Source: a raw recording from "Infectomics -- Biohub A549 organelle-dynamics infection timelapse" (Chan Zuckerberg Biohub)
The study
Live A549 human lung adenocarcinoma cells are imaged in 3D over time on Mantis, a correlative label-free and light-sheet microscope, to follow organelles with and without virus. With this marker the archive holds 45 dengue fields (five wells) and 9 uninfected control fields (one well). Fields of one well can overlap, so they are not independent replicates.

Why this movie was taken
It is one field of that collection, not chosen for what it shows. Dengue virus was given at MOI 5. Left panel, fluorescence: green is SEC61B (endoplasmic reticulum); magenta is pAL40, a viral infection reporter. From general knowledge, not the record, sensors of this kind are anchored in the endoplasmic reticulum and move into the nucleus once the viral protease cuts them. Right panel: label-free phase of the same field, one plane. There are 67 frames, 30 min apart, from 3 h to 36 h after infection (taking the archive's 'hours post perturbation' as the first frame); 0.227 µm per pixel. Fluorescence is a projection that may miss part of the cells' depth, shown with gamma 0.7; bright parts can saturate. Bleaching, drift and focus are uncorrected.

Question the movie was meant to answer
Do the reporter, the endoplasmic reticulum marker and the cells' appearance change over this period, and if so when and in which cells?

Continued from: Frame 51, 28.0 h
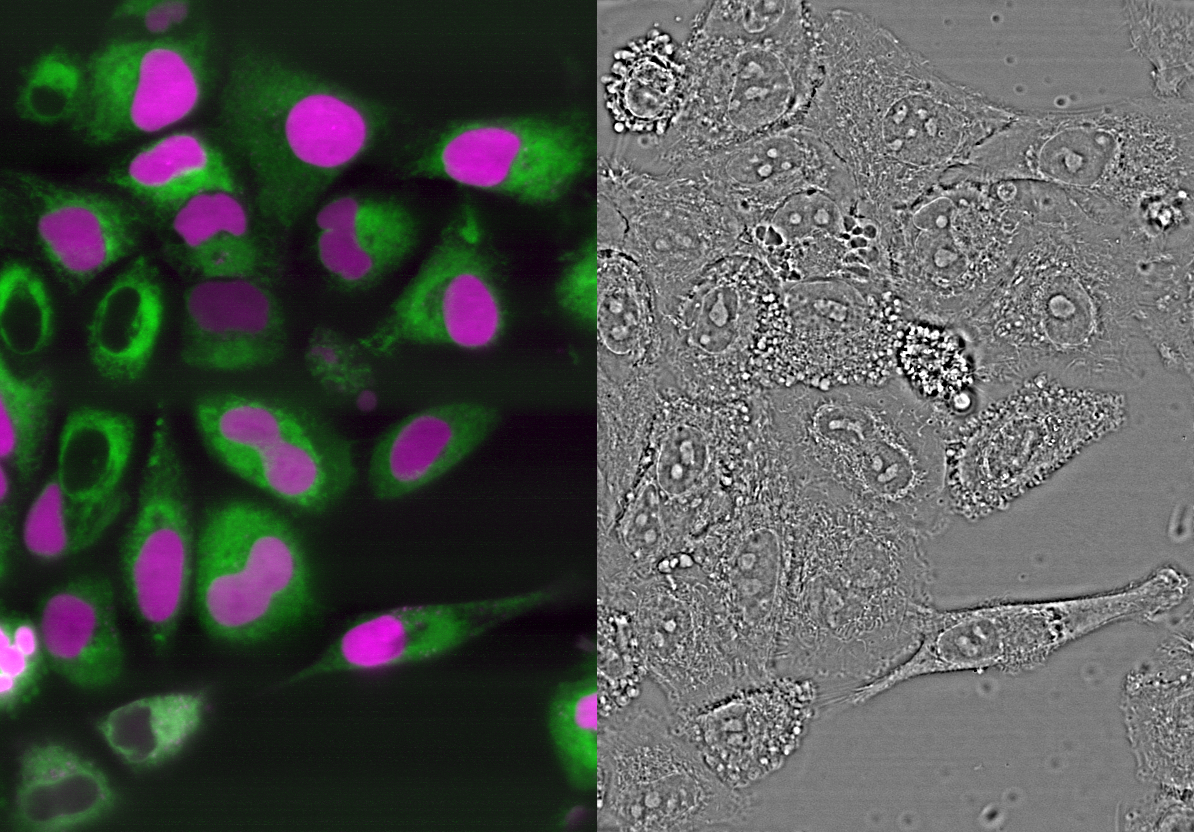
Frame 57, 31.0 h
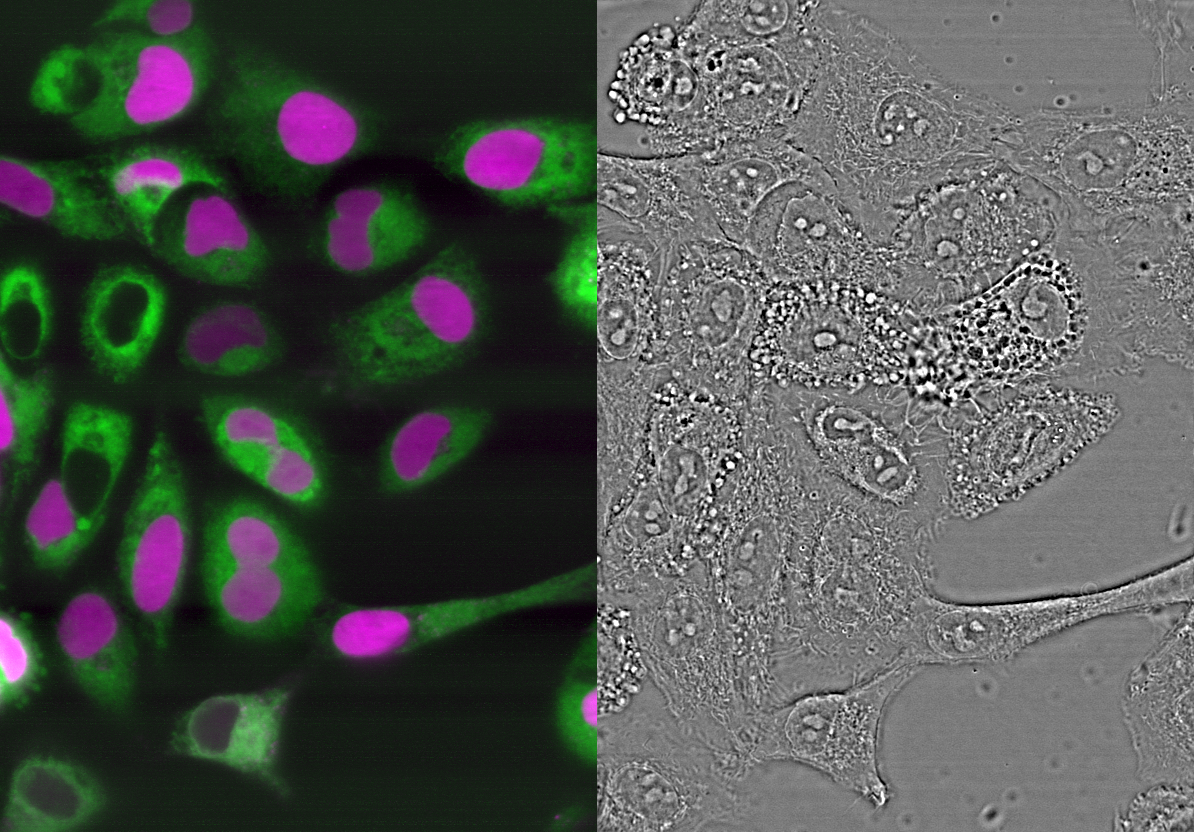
Vacuoles now open and close in one reporter-positive cell after another. Those flanking the cell higher in the cluster enlarge at 28.5-29 h and have resolved by 30 h. The bright, elongated migrating cell forms similar spaces in its cytoplasm at 28.5-29 h while its nucleus creases; the spaces close and the nucleus is smooth again by 31 h. From 30 h the free-edge cell beside the upper-cluster corpse fills with phase-dark vacuoles and its SEC61B becomes mottled with holes, while nuclear pAL40 persists. Repeated, reversible swelling suggests a shared stress. Infection is a plausible source, because uninfected control fields showed no such vacuoles, but the swollen compartment is unidentified.

That free-edge cell also spreads over the corpse as its SEC61B and pAL40 fragments fade. Epithelial cells elsewhere do eat apoptotic neighbours, yet the corpse is still distinct in phase at 31 h and no swallowed fragment is visible, so clearance is not shown.

The upper late-dividing daughter extends toward the migrating cell by 30 h, then spreads, its nucleus still dark, so infection there remains unreported. The lower strong-SEC61B daughter's nucleus constricts into two lobes without rounding, which suggests mechanical deformation.

The left-margin cell retains strong pAL40 and SEC61B, which favours a lobed, living nucleus over apoptosis.

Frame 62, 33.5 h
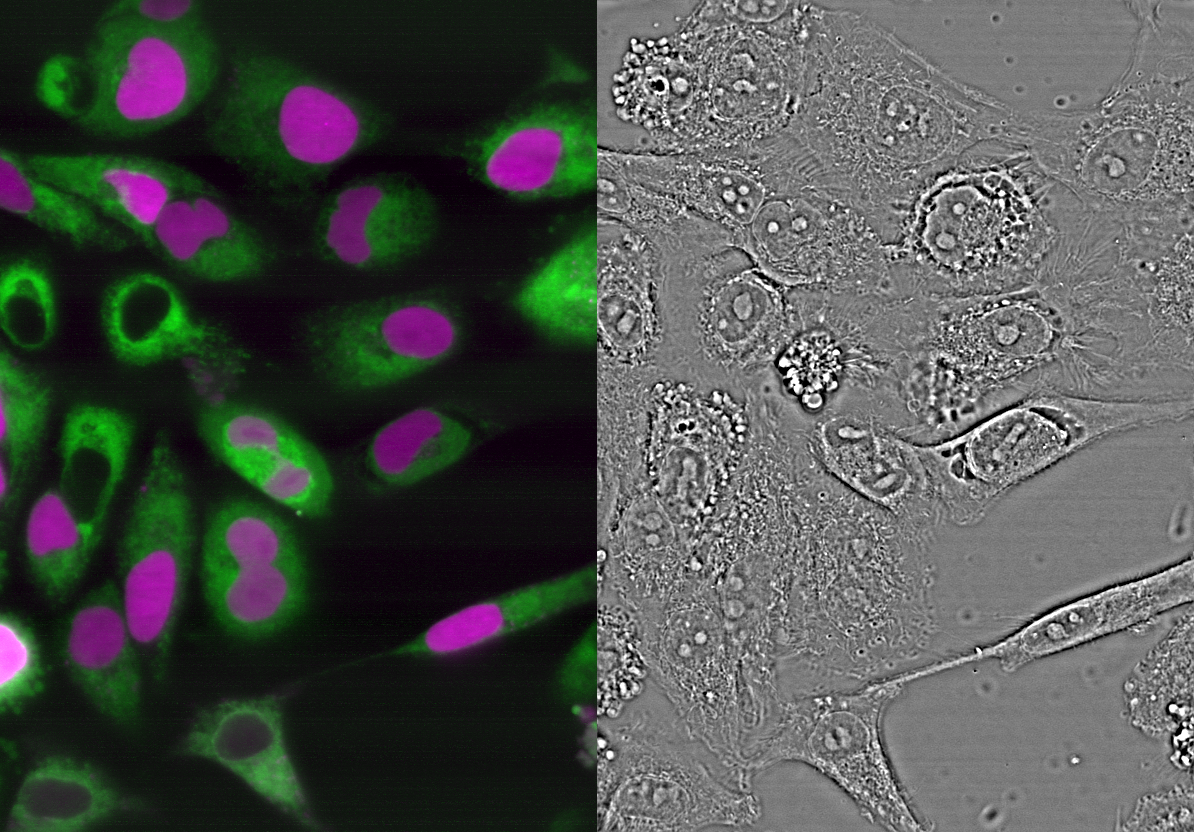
Two more reporter-positive cells apparently die. The cell at the centre of the upper cluster, packed with phase-bright vesicles for hours and with the lowest nuclear pAL40 of any reporter-positive cell there, keeps an indented nucleus until 32.5 h. By 33 h it is a blebbing body with pAL40 in small fragments, which suggests apoptosis. With it, all three cells whose nuclei were dimmest at 23 h have died. Low reporter may mark failing protein production rather than little infection, but this is a guess from three cells. The pattern is not absolute: at the right margin, a pAL40-bright nucleus gives way to fragments amid blebs from 32.5 h, though that cell is only partly visible.

A reporter-poor neighbour extends SEC61B-rich cytoplasm toward the central corpse by 33.5 h, perhaps closing the gap or beginning engulfment.

The vacuolated free-edge cell recovers, its SEC61B nearly even by 33.5 h, with the older corpse beside it still visible in phase. The smaller cell below it opens large spaces around its nucleus from 32 h, which are shrinking by 33.5 h.

The migrating cell creases its nucleus, then pulls it forward and draws out a thin tail. The late-dividing pair's nuclei stay dark. Nuclear pAL40 has faded in many survivors since 23 h. The pair's uncut cytoplasmic reporter fades too, so bleaching or lower expression probably contributes.

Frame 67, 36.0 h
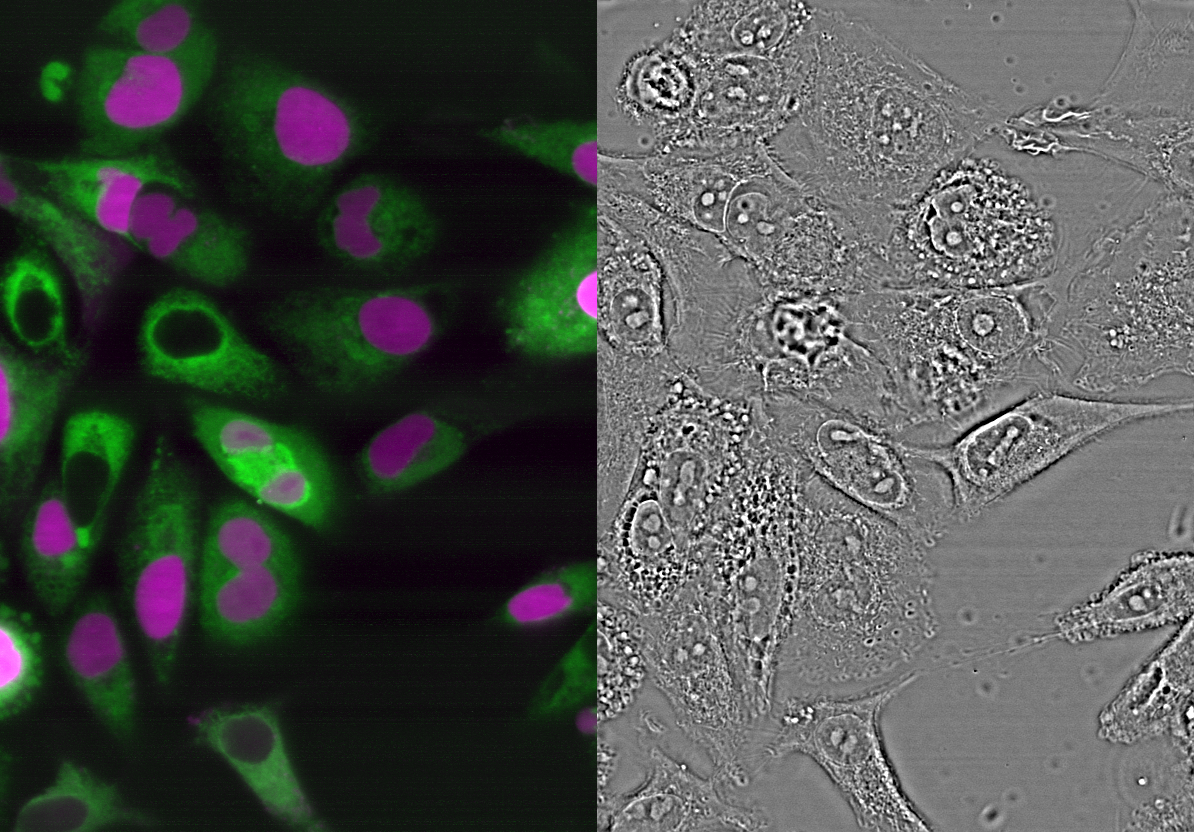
Most of the field ends infected-looking but functioning, with reporter-positive cells alive, motile and still holding nuclear pAL40, while the late-dividing pair keeps dark nuclei to 36 h. Protease activity became readable at about 6.5–14 h in most reporting cells, nuclear pAL40 peaked near 19–23 h and has since faded in many of them. Fading need not mean less protease, because bleaching and lower expression also dim the marker. In uninfected fields followed to 36 h the nuclei never fill and the ER keeps its pAL40, so slow reporter build-up does not explain the change.

The reporter-poor cell spreads into the central corpse's place as the pAL40 fragments fade by 35 h. In phase the corpse now lies over that cell, yet its SEC61B nuclear rim stays smooth and no engulfment cavity shows, so it may simply have crawled beneath.

ER disturbance stays patchy: in the cell with the crescent nucleus, small SEC61B-free holes appear from about 34.5 h as phase vacuoles spread, and the elongated lower-left cell also vacuolates. Control fields showed no comparable vacuoles, so infection probably contributes, though not every reporting cell is affected. The lower free-edge cell loses its tail attachment and shortens by 36 h. At upper left, a reporter-poor blebbed cell shrinks to a SEC61B remnant, probably dying, so death is not confined to reporting cells.

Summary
Dengue translates its polyprotein at the ER and cuts it with NS2B-NS3 protease. If pAL40 behaves like related sensors, that protease also releases it into the nucleus; in one such sensor, translocation began about 8 h after infection (PMC9640912). At 3 h pAL40 lay in puncta and over the ER, with dim nuclei. Nuclear signal rose in a few cells from about 6.5–8 h and in most reporter-bearing cells by 14 h, peaked near 19–23 h, then faded in many. Meanwhile pAL40 over the ER fell from about 0.6 to 0.1 of the SEC61B signal, as expected of an anchored pool being cut. During mitosis nuclear pAL40 dispersed and soon returned to daughter nuclei (12–12.5 h, 25–26.5 h), as expected of a soluble, imported product. One reporter-expressing lineage divided at 17–17.5 h and kept its nuclei dark to 36 h. SEC61B stayed continuous in most cells; juxtanuclear patches and, from 26.5 h, large vacuoles came and went. Several reporter-positive cells fragmented between 16.5 and 33 h, probably by apoptosis, while others crawled and divided. A reporter-poor cell also probably died by 36 h.

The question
The reporter clearly changes: compare 3 h with 12.5 and 19 h. Nuclear gain is staggered between cells, unreadable in reporter-poor cells and absent in the late-dividing pair. Three uninfected fields, all from one well, keep dark nuclei and ER-associated pAL40 to 36 h, so slow reporter build-up does not explain it. Thinning of the puncta and dimming of SEC61B also occur without virus; no SEC61B gain marked ER expansion. ER and cell appearance change in individual cells, as at 26.5 h (vacuoles), 31 h (mottled ER) and 36 h (the crescent-nucleus cell). Juxtanuclear patches (19 h) are poor evidence, because the mother cell at 3 h and uninfected cells have them. Vacuolation and fragmentation also appear in two other dengue wells and were not found in the control fields. Infection therefore probably contributes and imaging alone is an unlikely cause, but one control well and no viral staining leave single cells unproven.

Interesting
One lineage keeps pAL40 out of its nuclei through and after division (12.5, 19, 26.5, 36 h), as uninfected cells do. Its common ancestor may have escaped infection, restricted replication or carried a poorly cleaved sensor. The pattern is fairly certain, the cause unknown. Staining tracked cells for NS3 and double-stranded RNA, and blotting cloned resistant cells for sensor cleavage, would separate these.

The three reporter-positive cells with the dimmest nuclei at 23 h all died, at 24, 27 and 33 h, while most brighter ones survived. Failing protein synthesis, leaking nuclei or chance could explain this; the ranking is clear but rests on three cells, and brighter cells also died at 16.5 and about 32.5 h. Tracking many cells with a caspase reporter and a measure of translation would test it.

Large vacuoles open and close in several reporter-positive cells from 26.5 h, usually within about two hours. They could be ER swelling, endosomal swelling or blebbing; reversal is certain, identity is not. Luminal ER, endosomal and plasma-membrane markers, with correlative electron microscopy, would identify the compartment. Lobed and indented nuclei are less telling, since they also occur at 3 h and in uninfected cells.

